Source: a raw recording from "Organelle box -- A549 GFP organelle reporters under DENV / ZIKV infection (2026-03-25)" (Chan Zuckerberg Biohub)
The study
Live A549 human lung adenocarcinoma cells, each well carrying one GFP-tagged organelle marker, were imaged in 3D every 6 hours on a spinning-disk confocal in two uninfected wells, a dengue-infected well and a Zika-infected well.

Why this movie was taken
It is one of nine NPM1 fields from the Zika well (D1), part of a systematic collection for comparing organelles across conditions; it was not chosen for what it shows and may be uneventful. Left: GFP-tagged NPM1, a nucleolus marker, as a maximum projection that may not span the whole cell depth, shown with gamma 0.7; the brightest parts can saturate. Right: label-free phase reconstructed from brightfield, one plane. Only 4 frames, at 0, 6, 12 and 18 h after the first frame; filming began a few hours after virus was added, and the dose is not given. 0.353 µm per pixel. No channel reports which cells are infected. Cells can move, divide or detach unseen between frames, and bleaching, drift and focus are not corrected. Fields of one well may overlap and are not independent replicates.

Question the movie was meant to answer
In a well given Zika virus, do the NPM1 signal, the nuclei, or cell shape and number change over 18 h, and does any change differ from uninfected wells?

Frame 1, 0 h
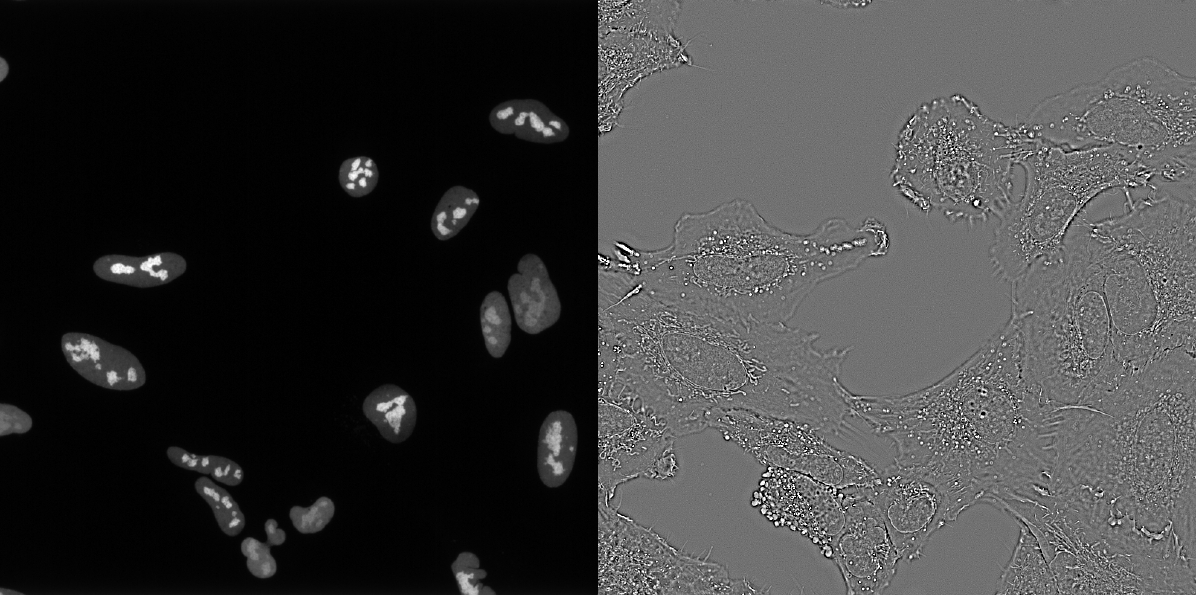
These A549 lung epithelial cells build ribosomes in their nucleoli, where RNA polymerase I transcribes rDNA and the transcripts are processed and assembled into subunits. NPM1 concentrates in the outer granular component, where late assembly occurs, and exchanges with a nucleoplasmic pool. Its partition between the two therefore reports nucleolar organization, but does not measure ribosome output. Zika replicates on ER membranes in the cytoplasm, although flavivirus capsid can reach nucleoli in other work. The experiment asks whether exposure changes NPM1, nuclei or cell survival.

Most cells here maintain organized nucleoli: NPM1 fills irregular, lobed bodies, often several per nucleus, over a dim nucleoplasm. The close-up shows this in two elongated nuclei. Other cells hold NPM1 more evenly, with a brighter nucleoplasm and faint nucleoli: the neighbouring pair within the dense group, the nucleus at the left edge, and lobed or fragmented-looking nuclei in the lower cluster. Nucleolar stress, recent mitosis, variable reporter expression or infection could explain them; one frame cannot separate these.

Most cells are spread and attached, with lamellae and retraction fibres. One cell in the lower cluster is packed with refractile vesicles or blebs, probably stressed, yet its nucleus appears to retain distinct nucleoli. Filming began hours after virus addition, so this is not an uninfected baseline.

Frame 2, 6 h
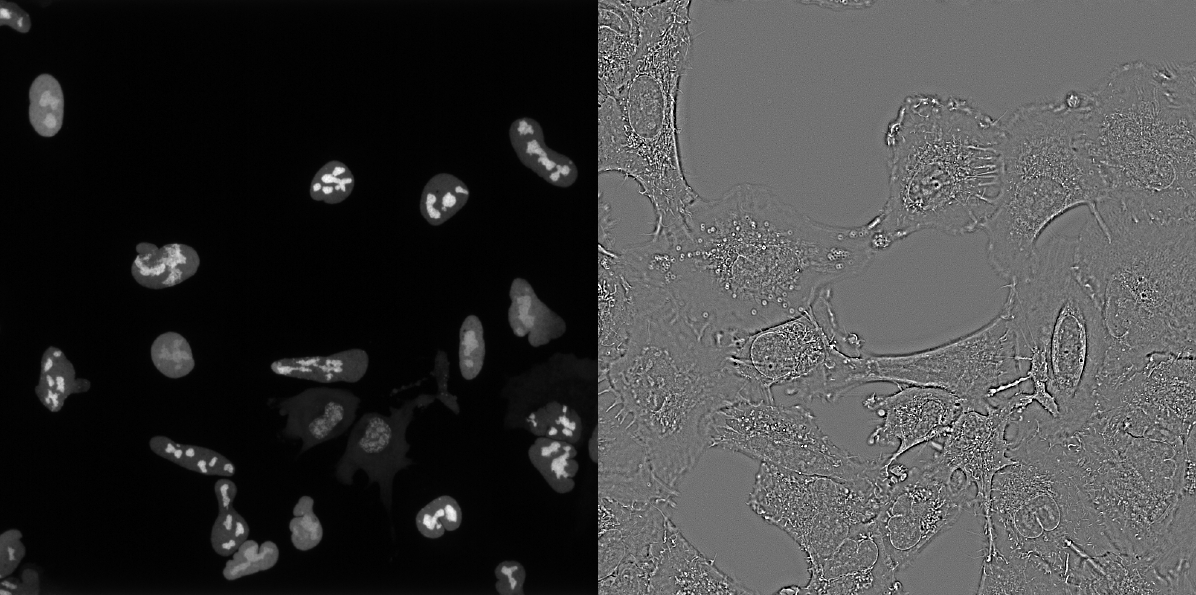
The population stays attached and growing or migrating: nuclei in the field rise from about 17 to 24 and cells have spread into former gaps, although six hours cannot separate division from immigration. Most nuclei keep distinct NPM1-rich nucleoli.

The new change is in the centre, where two neighbouring, contracted cells hold NPM1 in the cytoplasm as well as in finely granular nucleoli. They are probably daughters in early G1, rebuilding nucleoli and re-importing NPM1: they match in form and in total signal within about 5%, and identical pairs occur in uninfected wells, so infection is not needed. No division was caught. The faint, branched body beside them has no nucleus but joins one daughter by an NPM1-filled strand, so it is probably that cell's drawn-out process.

Near the right edge, a spread cell with a lobed nucleus and a jagged nucleolar fragment at its rim also has faint cytoplasmic NPM1. With no sister visible, a leaky nuclear envelope is a better guess there; a similar cell occurs in an uninfected well.

The two neighbours with diffuse NPM1 keep that pattern while moving apart, making recent mitosis a weaker explanation for them. Some nuclei are now indented or budded, yet retain nucleoli. The vesicle-packed cell has probably recovered: a flatter, granular cell holds its place, and its nucleus, unnecked before, is now a dumbbell with nucleoli in both lobes and a neck of about 4-5 µm. None of this identifies infection.

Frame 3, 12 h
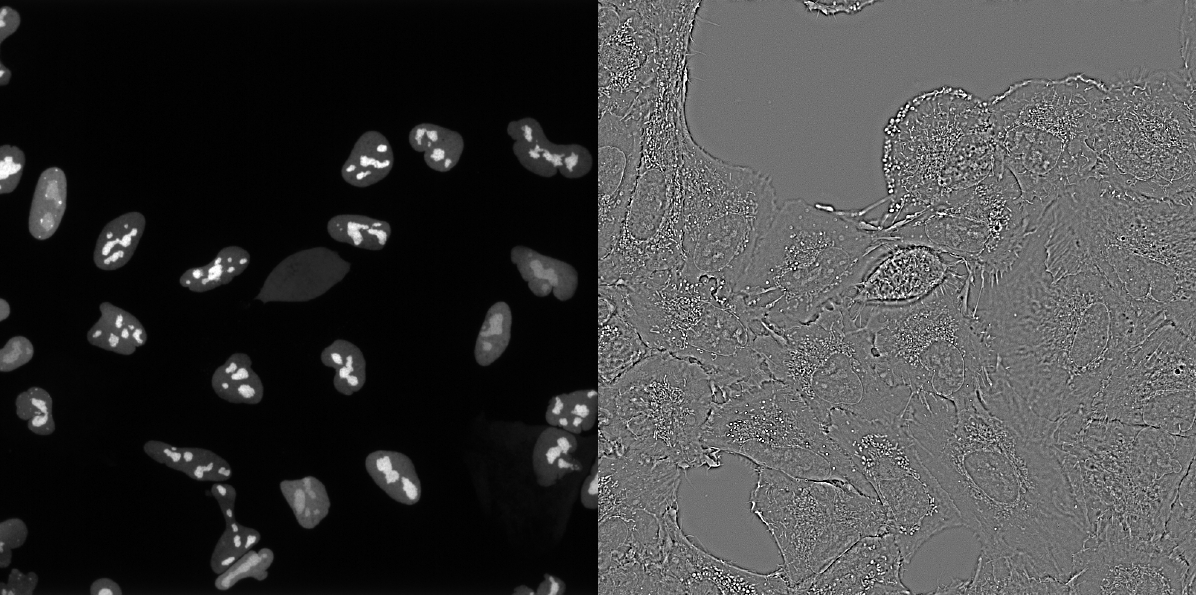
The monolayer keeps closing its gaps, and one central cell is probably in mitosis. It has contracted into a compact, refractile spindle held by retraction fibres, with NPM1 spread evenly through it and no nucleolus or nuclear outline. In dividing cells generally, nucleoli disassemble once rDNA transcription stops, and NPM1 disperses, part of it coating chromosomes (PMC4032110). Mitotic cells in the uninfected wells have the same texture and even, dim NPM1, which favours mitosis over dying. Theirs usually show a dark metaphase plate and this one does not, so the stage is unresolved.

The contracted pair with cytoplasmic NPM1 is no longer recognizable; spread cells there have compact nucleoli and dark cytoplasm. If these are the same cells, they re-imported NPM1 as daughters would, favouring recent division over lasting leakage. Near the right edge the cytoplasmic signal has changed cells: the upper nucleus's cytoplasm has cleared, while a faint fan now surrounds its lower neighbour, whose nucleolus reaches a ragged nuclear rim. Brief envelope ruptures that reseal could do this; in other cells cytoskeletal compression opens them (PMC8657813).

The two diffuse-NPM1 nuclei keep their pattern, suggesting a stable cell-to-cell difference. Another such nucleus, at left, now has small NPM1 foci, perhaps nucleolar reorganization. The dumbbell nucleus has drawn out a thinner neck, from about 4-5 to under 3 µm, probably under mechanical strain. No widespread nucleolar loss or cell death appears.

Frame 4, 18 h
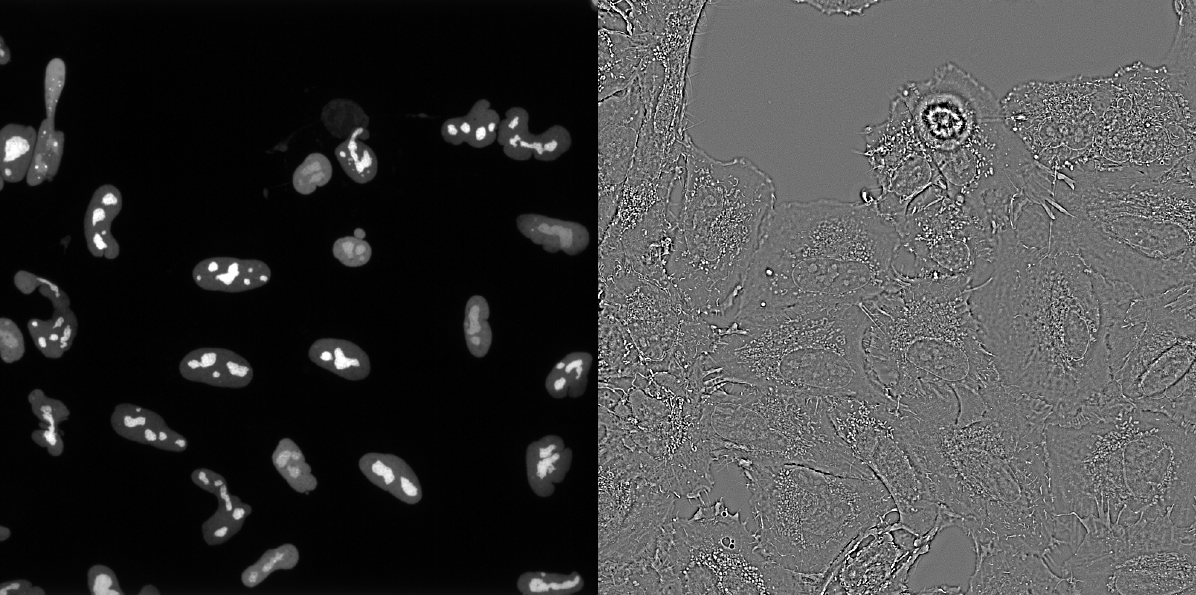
The clearest change is in nuclear shape: several nuclei bend, lobe or constrict while their nucleoli persist, and about half now have clearly indented outlines against about a third before. At the left, one is horseshoe-shaped, unless two overlap; another has a nucleolus stretched through its waist, and the focus-bearing nucleus has probably drawn out a bulb. The lower dumbbell's neck has thickened to about 4 µm, so such deformation can relax. Crowding and cytoskeletal tension could cause this. In other work Zika gathers ER into compartments beside the nucleus (PMC10754076), which might press on it, but indented nuclei are as common at this time in one uninfected well, though fewer in the other, so infection is not needed to explain them.

The compact central cell is gone. Two small nuclei nearby are probably its daughters: they share weak nucleolar contrast, match in total NPM1 within about 6%, and one carries a bud. A different, rounded, refractile cell now sits on the free edge. It covers just over a third of the compact cell's area, with dimmer, patchy NPM1 and no nucleolus, so dying or detaching fits better than mitosis. Around it, the broad lamella that fanned out before has given way to smaller cells with ragged margins, although the lower gaps keep shrinking.

The right-edge cytoplasmic NPM1 has gone. The two diffuse-NPM1 nuclei keep their pattern, now about 43 µm apart. There is no population-wide nucleolar collapse or death.

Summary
These A549 cells process rRNA and assemble ribosomal subunits in nucleoli, where NPM1 concentrates while exchanging with a nucleoplasmic pool. Most nuclei kept that arrangement from 0 to 18 h, so the nucleolus was broadly maintained. The population also spread: about 17 nuclei or partial nuclei at 0 h became 24 at 6 h and about 30 by 12 h, and stayed near that number at 18 h, as cells filled the central gap. Division and immigration cannot be separated.

Exceptions were local. At 6 h, two contracted, matching cells held NPM1 in the cytoplasm around granular nucleoli, probably as early-G1 daughters. Near the right edge, faint cytoplasmic NPM1 surrounded one spread cell at 6 h and its neighbour at 12 h, and was gone by 18 h. One compact cell at 12 h had evenly dispersed NPM1, probably in mitosis; two matching nuclei lay nearby at 18 h. A smaller rounded cell at the free edge at 18 h was more likely dying or detaching. About a third of nuclei were clearly indented or lobed at 0 to 12 h and about half at 18 h, with nucleoli mostly retained.

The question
The movie, with two fields from each uninfected well for comparison, answers partly. NPM1 shows no field-wide collapse or redistribution: all four frames contain mostly NPM1-rich nucleoli, with cytoplasmic signal confined to a few cells, chiefly at 6 and 12 h. Nuclei do change, with more indented or constricted outlines at 18 h. Cell number in the field rises between 0 and 12 h, and most cells stay spread; widespread rounding or loss is absent.

None of these changes is clearly different from uninfected wells. Uninfected fields also fill in, from 12-21 to 23-32 nuclei. They contain pairs with cytoplasmic NPM1 and granular nucleoli, mitotic cells with dispersed NPM1, and nuclei with diffuse NPM1. Indented nuclei reach about half at 18 h in one uninfected well but only about a quarter to a third in the other, so wells differ without virus. Few fields were compared and those of one well are not independent, so a small effect could be missed. With no infection marker, no pre-virus frame and an unknown dose, the result says little about infected cells themselves.

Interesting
First, two initially neighbouring nuclei keep weak NPM1 contrast through all four frames while moving from about 16 to 43 µm apart. This could be an inherited difference in reporter level or nucleolar state, or lasting stress. I am fairly confident it persists, but not of its cause; infection is not required, since uninfected wells have such nuclei. Tracking sister cells, then staining endogenous NPM1, fibrillarin and viral antigen with a nascent-rRNA label, would test this.

Second, one lower nucleus without a neck at 0 h, in the vesicle-packed cell, becomes a dumbbell at 6 h; its neck thins from about 4-5 µm to under 3 µm at 12 h and returns to about 4 µm at 18 h, with NPM1 bodies in both lobes. Its identity is probable. Reversible squeezing by the cytoskeleton or by perinuclear viral membranes could explain it; imaging lamin, actin and viral envelope protein every few minutes, with myosin inhibition, would distinguish these.

Third, cytoplasmic NPM1 seems to arise in two ways. The matched pair at 6 h fits recent division, with fairly good confidence because uninfected wells show the same picture. The right-edge cells, with lobed nuclei, ragged nucleolar edges and no sister in the same state, fit brief envelope rupture, with low confidence. Faster imaging with a chromatin label and an import reporter would separate re-import after mitosis from rupture.

